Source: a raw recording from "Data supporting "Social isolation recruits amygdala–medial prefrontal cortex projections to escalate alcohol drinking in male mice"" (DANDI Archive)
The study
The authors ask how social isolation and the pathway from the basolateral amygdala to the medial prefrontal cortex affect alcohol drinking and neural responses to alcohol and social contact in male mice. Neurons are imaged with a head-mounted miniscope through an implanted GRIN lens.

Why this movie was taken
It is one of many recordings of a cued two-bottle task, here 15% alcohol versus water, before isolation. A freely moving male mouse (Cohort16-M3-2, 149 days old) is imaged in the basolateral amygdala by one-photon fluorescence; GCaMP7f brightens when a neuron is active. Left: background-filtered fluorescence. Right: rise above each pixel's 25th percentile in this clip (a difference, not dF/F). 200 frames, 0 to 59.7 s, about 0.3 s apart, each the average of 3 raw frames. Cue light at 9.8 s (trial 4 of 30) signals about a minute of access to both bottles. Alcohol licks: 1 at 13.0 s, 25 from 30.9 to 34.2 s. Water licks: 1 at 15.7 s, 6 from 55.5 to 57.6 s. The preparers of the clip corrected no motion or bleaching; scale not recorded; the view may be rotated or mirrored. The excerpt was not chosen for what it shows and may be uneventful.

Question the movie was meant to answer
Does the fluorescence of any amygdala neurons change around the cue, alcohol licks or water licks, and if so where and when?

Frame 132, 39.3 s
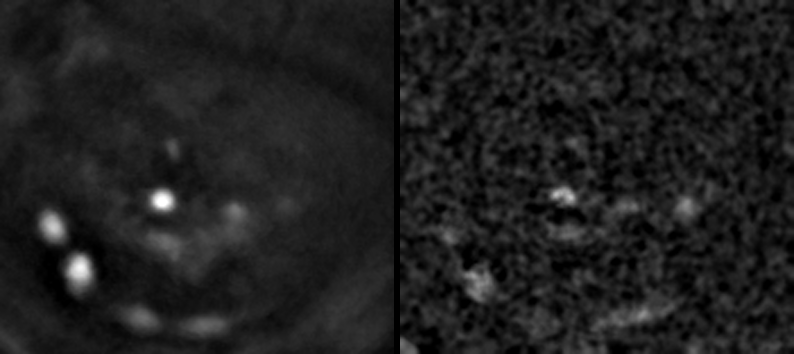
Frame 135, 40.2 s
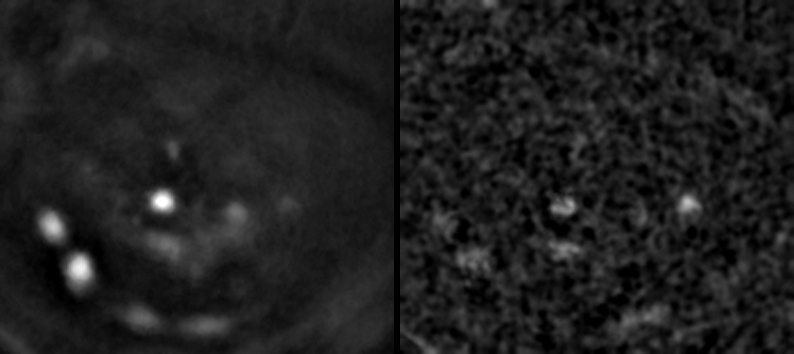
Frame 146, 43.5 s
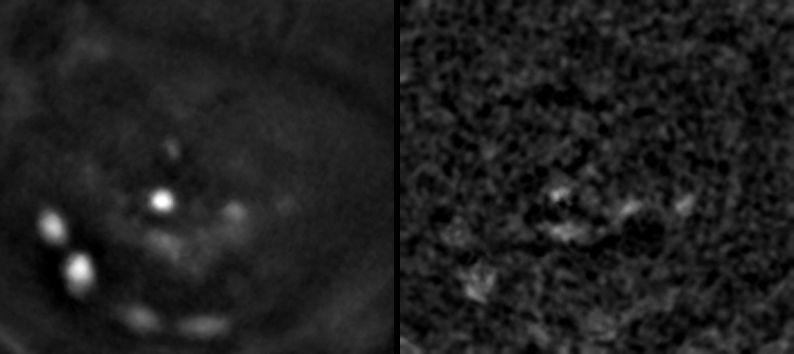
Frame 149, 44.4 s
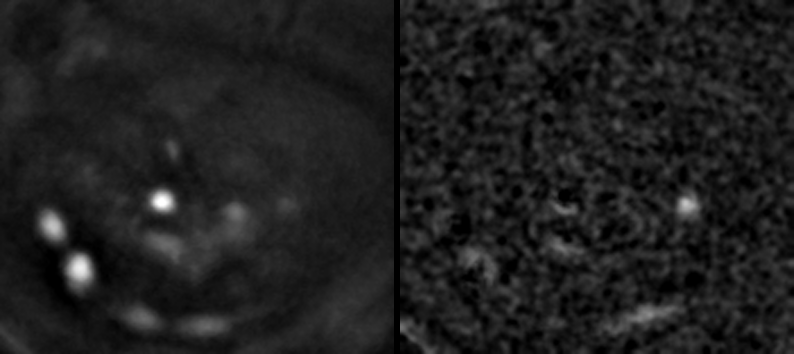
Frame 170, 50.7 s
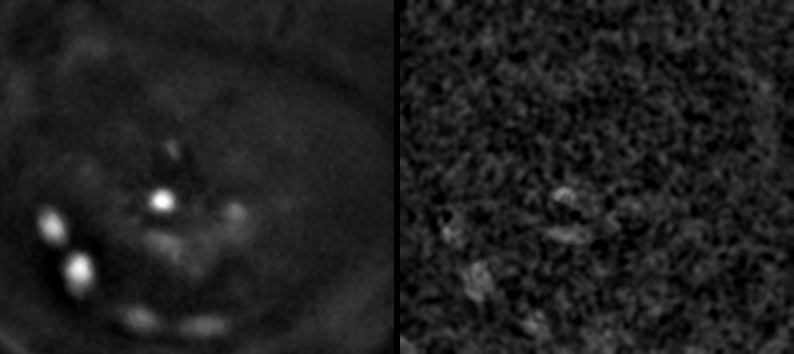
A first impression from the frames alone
The soft neuron's location appears to fall below baseline while the outlying neuron is in its longest bout. Seen: a compact dark patch lies where the soft neuron brightens at 12.3, 17.7 and 59.7 s. It is part of a dark band at 43.5 s, present at 44.1 s, and distinct at 45.9, 47.7 and 49.2 s. It has no obvious bright partner, and at 44.1 s the crescents on the bright cells are nearly absent. The outlying neuron is raised for most of this time. Notes 15-17 did not report it. Established: a fall below the resting level can only be seen if a cell has resting calcium or tonic firing, and basolateral amygdala interneurons can suppress projection neurons. Inference: the soft neuron may fire tonically and be held down while the outlying neuron fires, a possible push-pull pair. The two are not strictly exclusive, since both are raised at 12.3-13.5 s and 21.6 s. Defocus of a deep source, altered blood absorption or out-of-focus neuropil could also produce the dip.

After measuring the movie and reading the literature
One amygdala neuron dims for ten seconds
In one minute of video, one faint neuron in a mouse's amygdala dimmed to its lowest level for about ten seconds while another neuron was active, most simply because it paused firing; nothing here shows that the other neuron silenced it.

This rests on one cell and one long dip in one minute of one mouse. The tests that would show cause, signed traces over all 30 trials with axial-motion correction, could not be run.

What is seen. A soft-edged amygdala neuron lies below its own 25th percentile in 20 of 20 frames from 146 to 165 and in 33 of 35 from 133 to 167, about 39.6 to 49.8 s, so the dip begins earlier than first reported. It is 4 units below flanking times against frame noise of 0.62. Its unbroken run of 28 frames exceeds phase-randomised copies of the trace (p 0.009). The dark spot has the soma's shape and width, while rings and vessel-like points barely change. Blood absorption, neuropil and sideways motion are poor explanations. Axial motion is not excluded: bright cells show crescents in the same window, and motion and bright-cell regressors absorb 34-71% of the dip, though they absorb much of a visible positive event too.

What it probably means. A 25th percentile is not a resting level. If the cell usually has some activity, a pause lets its signal fall to a lower floor. A simple calcium model fits this, but its floor was fitted to the same trace, and the fall is at the fast edge of the cell's other decays. Tonic firing is inferred, not measured.

The other cell. Of the 32 lowest frames, 31 lie in bouts of the outlying neuron, but 24 come from one bout and two of five bouts have none. The correlation is -0.39 (p 0.028 and 0.019), weakening to -0.23 without the long bout. The soft cell falls after three of five onsets, once during decay of its own transient; it is below its percentile on average in one of five; and it starts falling before the long bout crosses threshold. The pair has the highest overlap of 72 in this movie, but 7 of 72 pass a test expecting 2.2, and comparable overlap occurs in three of five other movies. Shared behavioural state or chance explain it as well as inhibition.

In print. The source paper deliberately kept negative transients as decreased firing. Negative deviations from a calcium baseline, inhibited amygdala responses and, by citation, anticorrelated amygdala ensembles are known. What remains new is this single example.

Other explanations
1. One cell inhibiting the other, directly or through interneurons (about 0.08). For: highest overlap of 72 ordered pairs; r -0.53 in 107 quiet frames outside the long bout. Against: the soft cell falls within 3 s of 3 of 5 bout onsets, one of them (frame 73) during decay of its own transient, and does not at 2 of 5; its mean is below the percentile in 1 of 5 bouts; both are raised at 12.3 s; it falls from 38.4 s, before the other crosses threshold at 39.3 s.
2. Two groups following behavioural states without acting on each other (about 0.4 for the relation). For: soft goes with (228,232), r 0.55-0.59; outlying goes with (233,207) and the lower band, r 0.44-0.73. Against: five bouts, behaviour video not examined.
3. Chance overlap of slow traces, pair chosen after viewing (about 0.5 for the relation). For: r weakens to -0.23 without the long bout; similar overlap in 3 of 5 other movies. Against: both surrogate tests give p below 0.03, before any correction for choosing the pair.
4. Movement or focus (about 0.18 for the dip). For: bright-cell crescents in the same window, and regressors absorb 34-71% of the dip. Against: no bright partner, width unchanged, translation correction changes nothing, bright-cell signals correlate only 0.20-0.24 with the soft cell.
5. Haemodynamics, neuropil or a filter halo (about 0.05). Against: rings and vessel points unchanged; the outlying cell is 166 px away.
6. Percentile definition: guarantees some low frames, but not a 28-frame run (p 0.009).

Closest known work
Nearest for the dip: PMC13633117 (opened, passages), same dataset, keeps negative transients as decreased firing; the passages read contain no pairwise opposition.
PMC7815594 (opened, passages): inhibition of tonically active neurons appears as negative deviations; zebrafish and simulations.
PMC6281657 (opened, passages): BLA neurons inhibited by cues and outcomes (<5% before learning, many more after); event-locked.
Nearest for the pair: PMC11316773 (opened, passages), which cites Fustinana et al. 2021 (not opened, not found by search) for two functionally anticorrelated BLA ensembles in social exploration; populations, not a pair during drinking.
PMC13735391 (opened, passages): pairwise BLA calcium similarity by distance, mainly under anaesthesia.
PMC7166205 and PMC6984813 (abstracts in search only): amygdala feedback and feedforward inhibition.
Left as new: only this single example, a ten-second unprompted dip in one cell overlapping another's bout.

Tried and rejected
- My earlier draft said most bout onsets lack a drop in the soft cell; the numbers in a check show a drop at 3 of 5, corrected here. It also gave the pause 0.8 and motion 0.08, changed to 0.7 and 0.18 after a check.
- skimage registration failed; a least-squares translation fit was used. It lowers residuals only from 2.65 to 2.62, so motion is not fully corrected.
- First survey was not detrended and its counts are not used.
- Overlap p of 0 by circular shift is not proof: five bouts, thresholds and pair chosen after viewing.
- Lick explanation: soft cell was +1.5 in the main alcohol bout and +2.9 in the late water licks; no lick falls in the dip.
- Data preparation: each frame averages 3 raw frames, which cannot make a ten-second dip. The 8-bit band-pass filtering gives shallow halos near a cell, not a soma-shaped spot 166 px away. The dark display does depend on the clip's 25th percentile, so a longer clip could place the zero elsewhere; the drop against flanking frames does not depend on it. Excerpting to one trial limits the bouts to five.

